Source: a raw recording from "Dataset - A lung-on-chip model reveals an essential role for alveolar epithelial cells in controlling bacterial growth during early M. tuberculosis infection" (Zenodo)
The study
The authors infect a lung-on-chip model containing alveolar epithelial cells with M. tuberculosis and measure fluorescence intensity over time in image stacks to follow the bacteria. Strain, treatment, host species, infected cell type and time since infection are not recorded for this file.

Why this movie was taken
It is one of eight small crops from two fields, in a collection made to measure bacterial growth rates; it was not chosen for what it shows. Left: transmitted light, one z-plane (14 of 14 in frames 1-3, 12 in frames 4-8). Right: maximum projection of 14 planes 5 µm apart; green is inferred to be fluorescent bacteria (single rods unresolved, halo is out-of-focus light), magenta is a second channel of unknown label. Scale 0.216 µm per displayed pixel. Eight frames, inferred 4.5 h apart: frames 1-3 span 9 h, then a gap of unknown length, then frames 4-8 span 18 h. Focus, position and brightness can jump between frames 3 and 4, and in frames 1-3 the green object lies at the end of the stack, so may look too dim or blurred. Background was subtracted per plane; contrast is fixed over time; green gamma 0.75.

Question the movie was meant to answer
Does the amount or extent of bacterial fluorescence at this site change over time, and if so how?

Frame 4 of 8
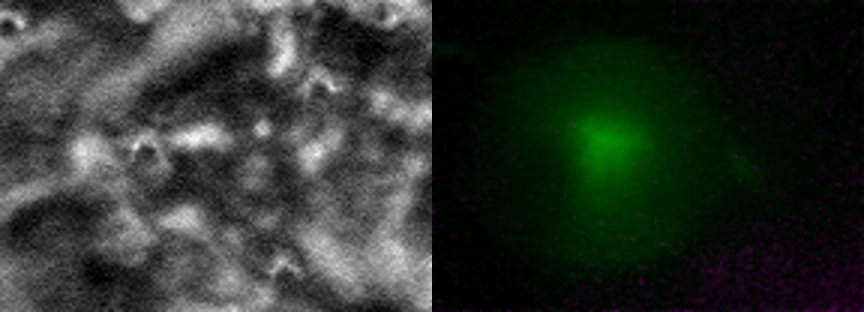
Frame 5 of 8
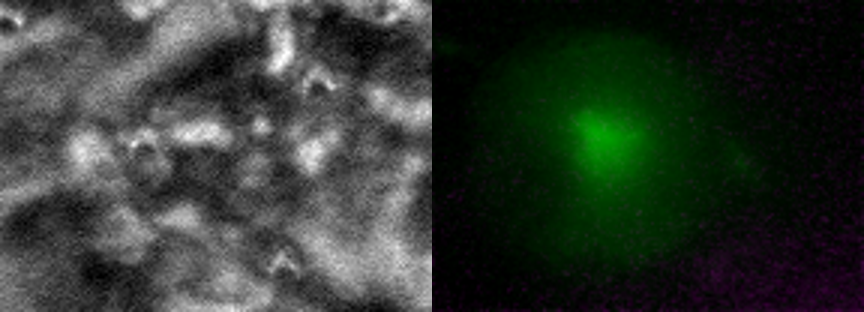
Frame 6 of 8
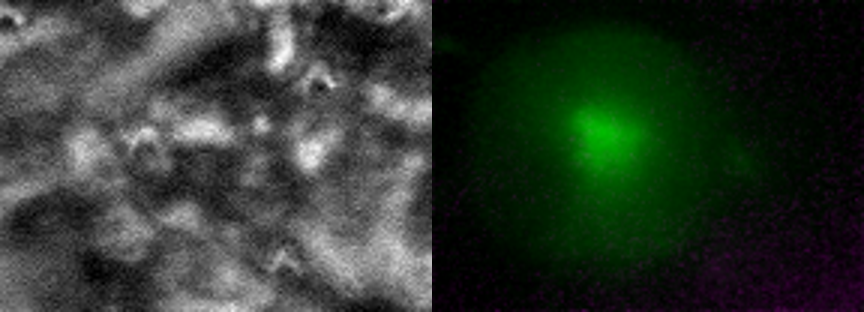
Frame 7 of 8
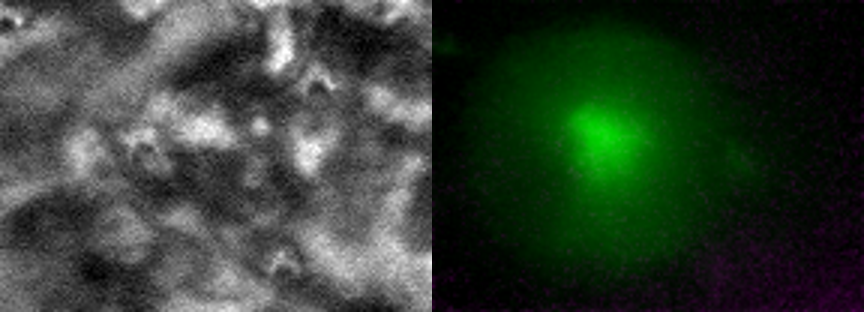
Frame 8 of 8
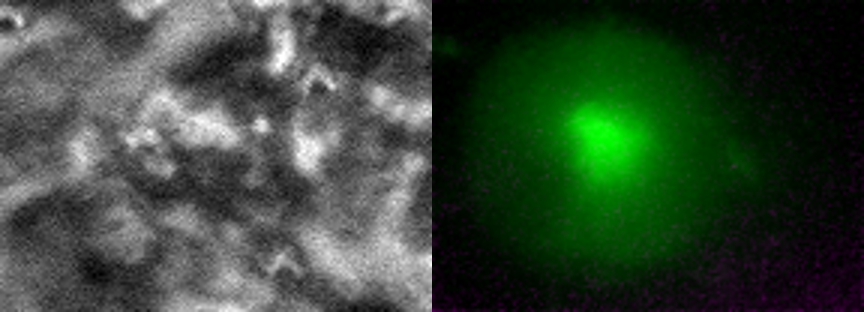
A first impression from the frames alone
The bacterial mass and the refractile material extend together on the same flank. Seen: from frame 5 the upper lobe of the M. tuberculosis core gains most, and by frames 7-8 it is among the brightest parts. In frames 6-8 the refractile material over the focus grows from a compact bar into a broad slanted patch toward that same lobe, more than doubling in area. Established: dense bacterial cords can scatter light, and infected cells can remodel or fill with lipid. Inference: the growth is directional, and the refractile patch is either the bacterial mass itself or a host compartment being filled. If it is bacterial bulk, transmitted light would give a label-free measure of growth that does not depend on reporter level.

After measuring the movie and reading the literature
Refractile patch widens beside a growing tuberculosis focus
In 2 of 4 lung-on-chip sites, both from one imaging field, a bright patch beside a brightening tuberculosis focus more than doubled in area in the label-free image, but at this site the bacterial signal was not shown to spread into that patch.

The decisive test, following the refractile material through the raw z-planes, cannot be run: one plane per time point is stored. The test that could be run came out against the claim that both materials extend together at this site.

The focus, inferred to be fluorescent M. tuberculosis, brightened about threefold over frames 4-8. Beside it, bright transmitted-light area grew from 72 to 163 µm2, while bright area elsewhere stayed flat. No other disc among 859 overlapping ones in the field gained as much, and the pores match closely between frames. That half of the observation stands, and whole-field focus change does not explain it.

The upper green lobe did gain more from frame 4 (3.16-fold against about 2.55), robust to half a pixel of error. From frame 5, the interval claimed, the difference disappears (2.16 against 2.10 and 2.08). Most of the refractile gain, 83%, lies outside the sharp green core. Green there rose no more than chance placement predicts: 3 of 11 rotated patches did as well from frame 4, all 11 from frame 5. Extra green at 5% of peak would have been detected; 2% is borderline.

Patch growth passes its null in 2 of 4 sites, this one and crop-25-4, both in one field. Crop-24-6 shows a small streak within its null range. Crop-24-3 shows no area gain despite a similar fluorescence rise, so refractile area is not a general substitute for fluorescence. In crop-25-4, green in the patch does exceed all rotated patches from frame 4, by 5%, so slight bacterial extension there is possible.

The best reading, an inference, is a thickening aggregate, or the cell region holding it, whose bright edge in phase contrast widens. The source used phase contrast and calls those images poor; halos are intrinsic to the method. All 10 pores measured in four movies are brighter on their upper side, and the gain lies above the focus in 4 of 4 crops, so optics could set the flank. Against this, the patch reaches about 7 µm, and crop-24-3 has the same shading without it. A filling host compartment remains possible. Timing is also loose: from frame 4 to 5 green rose 31% while patch area barely moved.

Projection and gamma could hide a dim extension, and local vertical movement is not excluded. The nearest paper opened, PMC10642369, describes dense cords enlarging on the same kind of chip, with host lipid droplets. What is left is a modest label-free counterpart at two sites. An early registration error of mine, misplaced field 25 pores (exposed), was corrected in a check.

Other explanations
(a) Host compartment filling, cell rounding, thickening or lipid change: about 0.2. For: the main patch lies mostly outside the core with no detectable excess green. Against: no lipid or membrane label; no test possible here.

(b) Directional bacterial growth into the patch, as first proposed: about 0.15. For: upper-lobe bias from frame 4 is robust to 0.5 px; sharp-green area grew more in the upper half (94 to 148 px) than the lower (115 to 155; a check, older registration); sector correlation with green fold r=0.85, with 1 of 11 rotations as good (older registration); crop-25-4 patch has a 5% green excess from frame 4 (1.050, rotated maximum 1.017), though only 1.016 from frame 5 (1 of 11 as good). Against: main-movie patch green is within its rotated null, and the lobe bias is absent from frame 5. Green below about 2-5% of peak would be missed.

(c) Focus or z drift: about 0.1. Against: pores match at 0.97-0.98 and far-field area is flat. Local vertical movement of the object, or the frame 4-5 step being a focus change, cannot be excluded with one plane.

(d) Fluorescence leak or display saturation: under 0.01. Gain avoids the green peak; green saturation is 0.016% of frame 8.

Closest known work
Nearest: PMC10642369 (opened, passages). Dense M. tuberculosis cords enlarge in alveolar epithelial cells and macrophages on the same kind of chip, often with host lipid droplets. Same: growing aggregates. Differs: fluorescence and electron microscopy; no refractile area followed in the passages read. What is left as new: only that label-free bright area beside 2 of 4 foci more than doubled while fluorescence rose.

PMC7735758 (opened): source; growth from fluorescence only.

PMC5319838 (opened, passages): phase contrast plus fluorescence of aggregates growing in dying macrophages; phase used for cell borders.

PMC5526147 (opened, passages): halos as a phase-contrast artefact.

PMC8178828 and PMC2882339 (abstracts only): aggregate area by fluorescence; microcolony imaging without host cells.

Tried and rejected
Misplaced field 25 pore coordinates (exposed), redone; area results barely changed, but the lobe result became more robust from frame 4. Pore shading by dipole angle failed in field 25 for the same reason; the corrected arc comparison gives 10 of 10 brighter above. Pixelwise correlation of transmitted-light and sharp-green change: r=0.09 at zero offset, best 0.58 only after a 10 px upward shift (older registration). A second refractile object at right barely changed in mean brightness (-5 to 4). A check failed and was rerun.

COULD THE DISPLAY HAVE PRODUCED IT? Maximum projection spreads out-of-focus green and can hide a dim extension; per-plane background subtraction, smoothing and 8-bit gamma decoding limit fold changes. The patch comes from one chosen plane: field-wide focus change is excluded, local vertical movement is not. The 93 x 67 µm crop was chosen around a growing focus, so 2 of 4 is not a frequency.

